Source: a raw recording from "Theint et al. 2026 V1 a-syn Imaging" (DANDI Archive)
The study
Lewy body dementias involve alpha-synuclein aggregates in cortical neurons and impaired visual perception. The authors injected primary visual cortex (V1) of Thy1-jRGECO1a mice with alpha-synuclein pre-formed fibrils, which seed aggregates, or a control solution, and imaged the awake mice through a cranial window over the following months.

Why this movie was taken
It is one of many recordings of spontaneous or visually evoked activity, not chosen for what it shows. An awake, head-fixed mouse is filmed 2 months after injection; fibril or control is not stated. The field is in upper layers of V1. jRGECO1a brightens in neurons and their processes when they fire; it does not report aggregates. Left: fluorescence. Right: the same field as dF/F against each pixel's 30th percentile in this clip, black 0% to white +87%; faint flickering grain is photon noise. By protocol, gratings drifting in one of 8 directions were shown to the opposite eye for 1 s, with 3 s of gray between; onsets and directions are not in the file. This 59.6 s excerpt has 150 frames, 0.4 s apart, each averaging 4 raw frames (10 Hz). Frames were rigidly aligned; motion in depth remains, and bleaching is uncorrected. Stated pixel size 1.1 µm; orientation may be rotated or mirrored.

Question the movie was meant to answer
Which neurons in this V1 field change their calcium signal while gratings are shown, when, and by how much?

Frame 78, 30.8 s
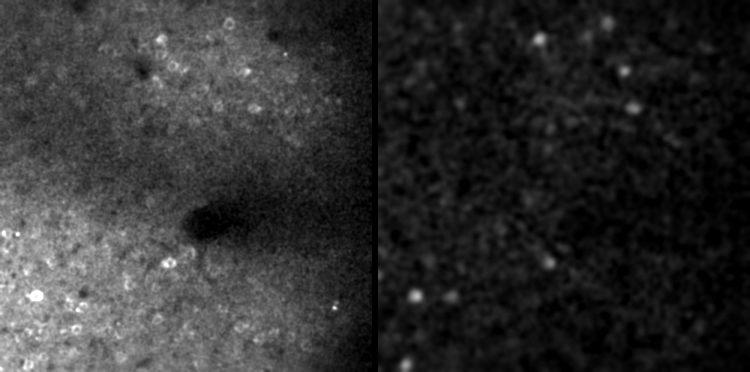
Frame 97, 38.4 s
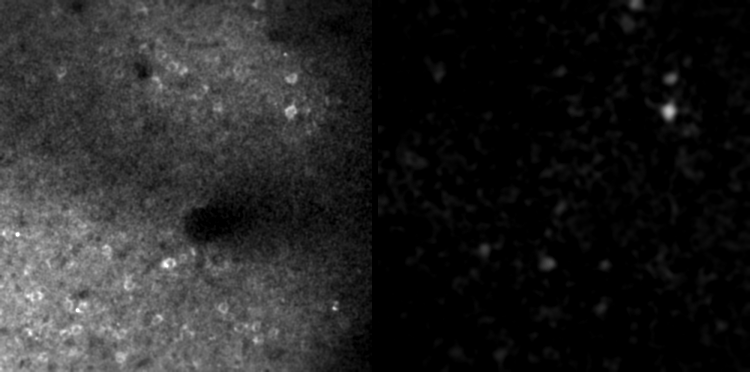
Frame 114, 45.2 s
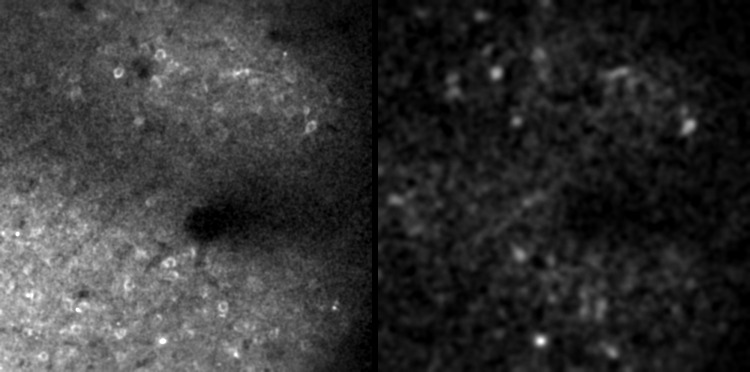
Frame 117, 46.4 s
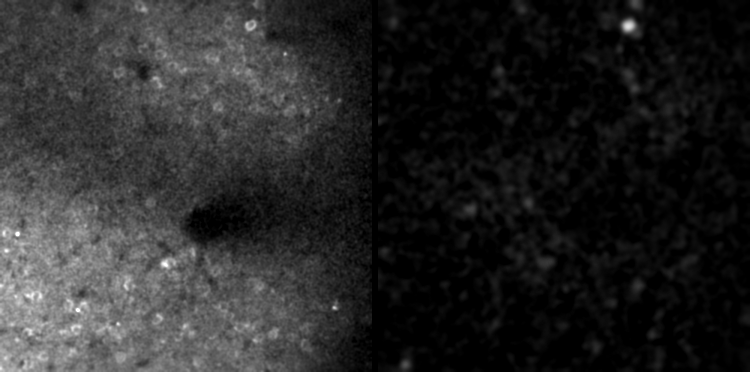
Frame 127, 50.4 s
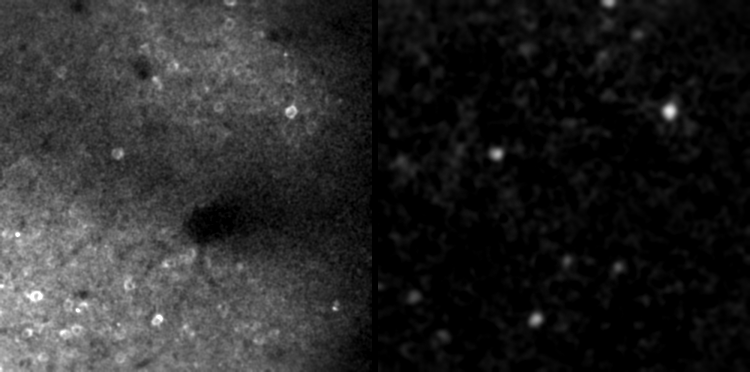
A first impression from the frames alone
A second pair of distant neurons fires together twice, about 16 s apart, like the pair already noted. Seen: these two somata are almost the only cells raised across the vessel at 32.0 s, fading from a peak beyond +87% at 31.6 s. What look like the same two positions are bright together at 47.6 s, with neuropil low. The notes report a different pair (vessel shadow plus lower edge) at 39.2 and 55.2 s, also 16 s apart. Inference: 16 s is four 4 s grating cycles. If the 8 directions were shown in ordered 45-degree steps, four cycles later brings the same orientation moving the opposite way, so orientation-tuned cells should recur at 16 s and direction-tuned cells at 32 s. Shuffled directions, or chance among about 100 sites, are the main alternatives. Against exclusivity, the cell beside the gap also fires at 3.2 and 23.2 s, and both cells are partly raised at 30.4 s.

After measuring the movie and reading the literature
Two distant visual neurons repeatedly fire together
Two nerve cells about a tenth of a millimetre apart in a mouse's visual cortex lit up together four times in one minute, and the 16-second gap between two of those times does not look special.

V1 neurons that prefer similar gratings can lie far apart in mouse cortex, so distant cells lighting together is unsurprising. The first reader saw such a pair and asked whether its 16 s interval revealed an ordered list of directions. The decisive test, alignment to logged directions, cannot be run: neither onsets nor directions are in the file.

The pair is real. The same two somata, at display positions (174,65) and (256,108), are bright at 31.6-32.0 s and again near 47.6 s. But they are not confined to those times. Cell A has 5 events and B has 6; 4 are joint, against 0.9 by circular shift (p=0.007), and only 1 of the 6 intervals between joint events is 16 s. Nor are they exclusive: nearly alone at 32.0 s, but at 47.6 s two lower cells are as bright.

A link to gratings is only partly shown. The population is locked to the 4 s cycle in 5 of 5 grating movies (each p=0.0005) and not in the black-screen movie (p=0.93). Cell A is locked (p=0.004); B is not (p=0.81), and neither is their joint signal (p=0.18). At the best phase only 11 of 287 sites here rise reliably, against 8 that fall.

The 16 s idea is not supported. Similarity four trials apart had p=0.010 at one window, but p=0.17 after correction over windows; 1 of the other 4 grating movies passes (p=0.038). The test would miss an effect in 5% of cells (power 0.25; 0.9 for 10%). Recurring pairs are commoner at 10.0 s than at 16 s. Recurrence at 32 s passes in 3 of 5 grating movies, which hints at a fixed unordered list, but neither movie of this mouse passes and the black-screen movie nominally does (p=0.040).

Could processing have made it? Rigid alignment, 4-frame averaging and the 30th-percentile baseline cannot easily create compact events in two separate somata, and frames are unrepeated. A static speck correlates 0.29 and 0.34 with the pair, so a little shared brightness remains, but r stays 0.51 after global removal. The excerpt of 15 cycles does limit every recurrence test.

I commit to a correlated pair whose 16 s interval is incidental. It is one of 91 distant pairs of sites with r>=0.58 (3.4 by shift), and would not stand alone after correction over pairs. Shared tuning or shared arousal is untested. Its persistence is unknown, as B was not found a month later. The nearest paper opened, PMC4040453, already reports distance-independent signal correlation. The source paper could not be opened. Nothing here bears on alpha-synuclein.

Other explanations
1. Directions in ordered 45-degree steps, same orientation every 16 s (about 5%). FOR: this movie's single-window p=0.010; mouse 899 window-corrected p=0.038. AGAINST: window-corrected p=0.17 here, 0.33, 0.79, 0.73 in the other three grating movies; at selected windows the other four give p=0.34-0.97, pooled 0.78 without this movie. Injected tuning is found with power 0.9 in 10% of cells but 0.25 in 5%, so a sparse effect is not excluded.
2. A fixed, not angle-ordered list of 8 directions repeated every 32 s (about 45%). FOR: window-corrected p=0.005, 0.001, 0.038 in mice 899, 969, 698. AGAINST: not in either movie of mouse 458 (0.071, 0.57); the black-screen movie also gives 0.040, although its mean over windows does not (p=0.29); the mean over windows fails in 969 (0.11); no common order aligned across mice. For this pair, 31.6 s has no partner trial 32 s away inside the clip, and the trials 32 s before 47.2 and 51.2 s show no joint event. It would not make 16 s special.
3. Shared arousal or movement (about 35%, may combine with tuning). FOR: B and the joint signal are not 4 s locked; field-wide rise at 51.2 s. AGAINST: partial r 0.51 after global removal; few other cells at 32.0 s.
4. Chance coincidence among many sites (under 10%). FOR: chosen by eye; median maximum r under shift over all far pairs is 0.66, above this pair's 0.60. AGAINST: the excess of 91 pairs over 3.4.
5. Axial motion, averaging or splice (under 5%). FOR: speck correlations 0.29 and 0.34. AGAINST: compact somatic events, unrepeated frames, speck steady at the two events.

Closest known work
Nearest opened: PMC4040453 (mouse V1, 8 grating directions, anaesthetised): pairwise signal and noise correlations; signal correlation does not depend on distance between somata. Same: distant V1 pairs can share grating responses. Differs: directions known there. Nothing general is left as new here; only this pair's instance.
PMC8376248 (opened): awake mouse V1 ensembles, evoked and spontaneous, tested by circular shifts; many neurons are lost between sessions. Differs: one grating direction, weeks of tracking.
PMC6181368 (opened): Thy1-jRGECO1a responses to 8-direction gratings; no pair analysis.
PMC8643497 (opened): striatal fibril seeding, S1; correlation raised during whisking, not at rest. Differs: area; group unknown here.
PMC5519560 (abstract only): grating-driven neuropil in mouse V1.

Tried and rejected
My first draft called both cells grating-driven; a check does not support that for B, so it is withdrawn. Whole-trace lag analysis with circular shifts was dropped: slow drift and short-term correlation inflated many lags. A 2 s window without pre-trial subtraction was dropped likewise. Single-window p values are superseded by the window-corrected ones. Period-lock medians failed (nan) and are replaced by the block-rotation test. Aligning an 8-position list across movies gave no consistent rotation. Tracking to 3 months failed for B. The black-screen movie does not match this field (r 0.10), so it is only a population control. Sites are automated peaks and may split a soma or miss silent cells.

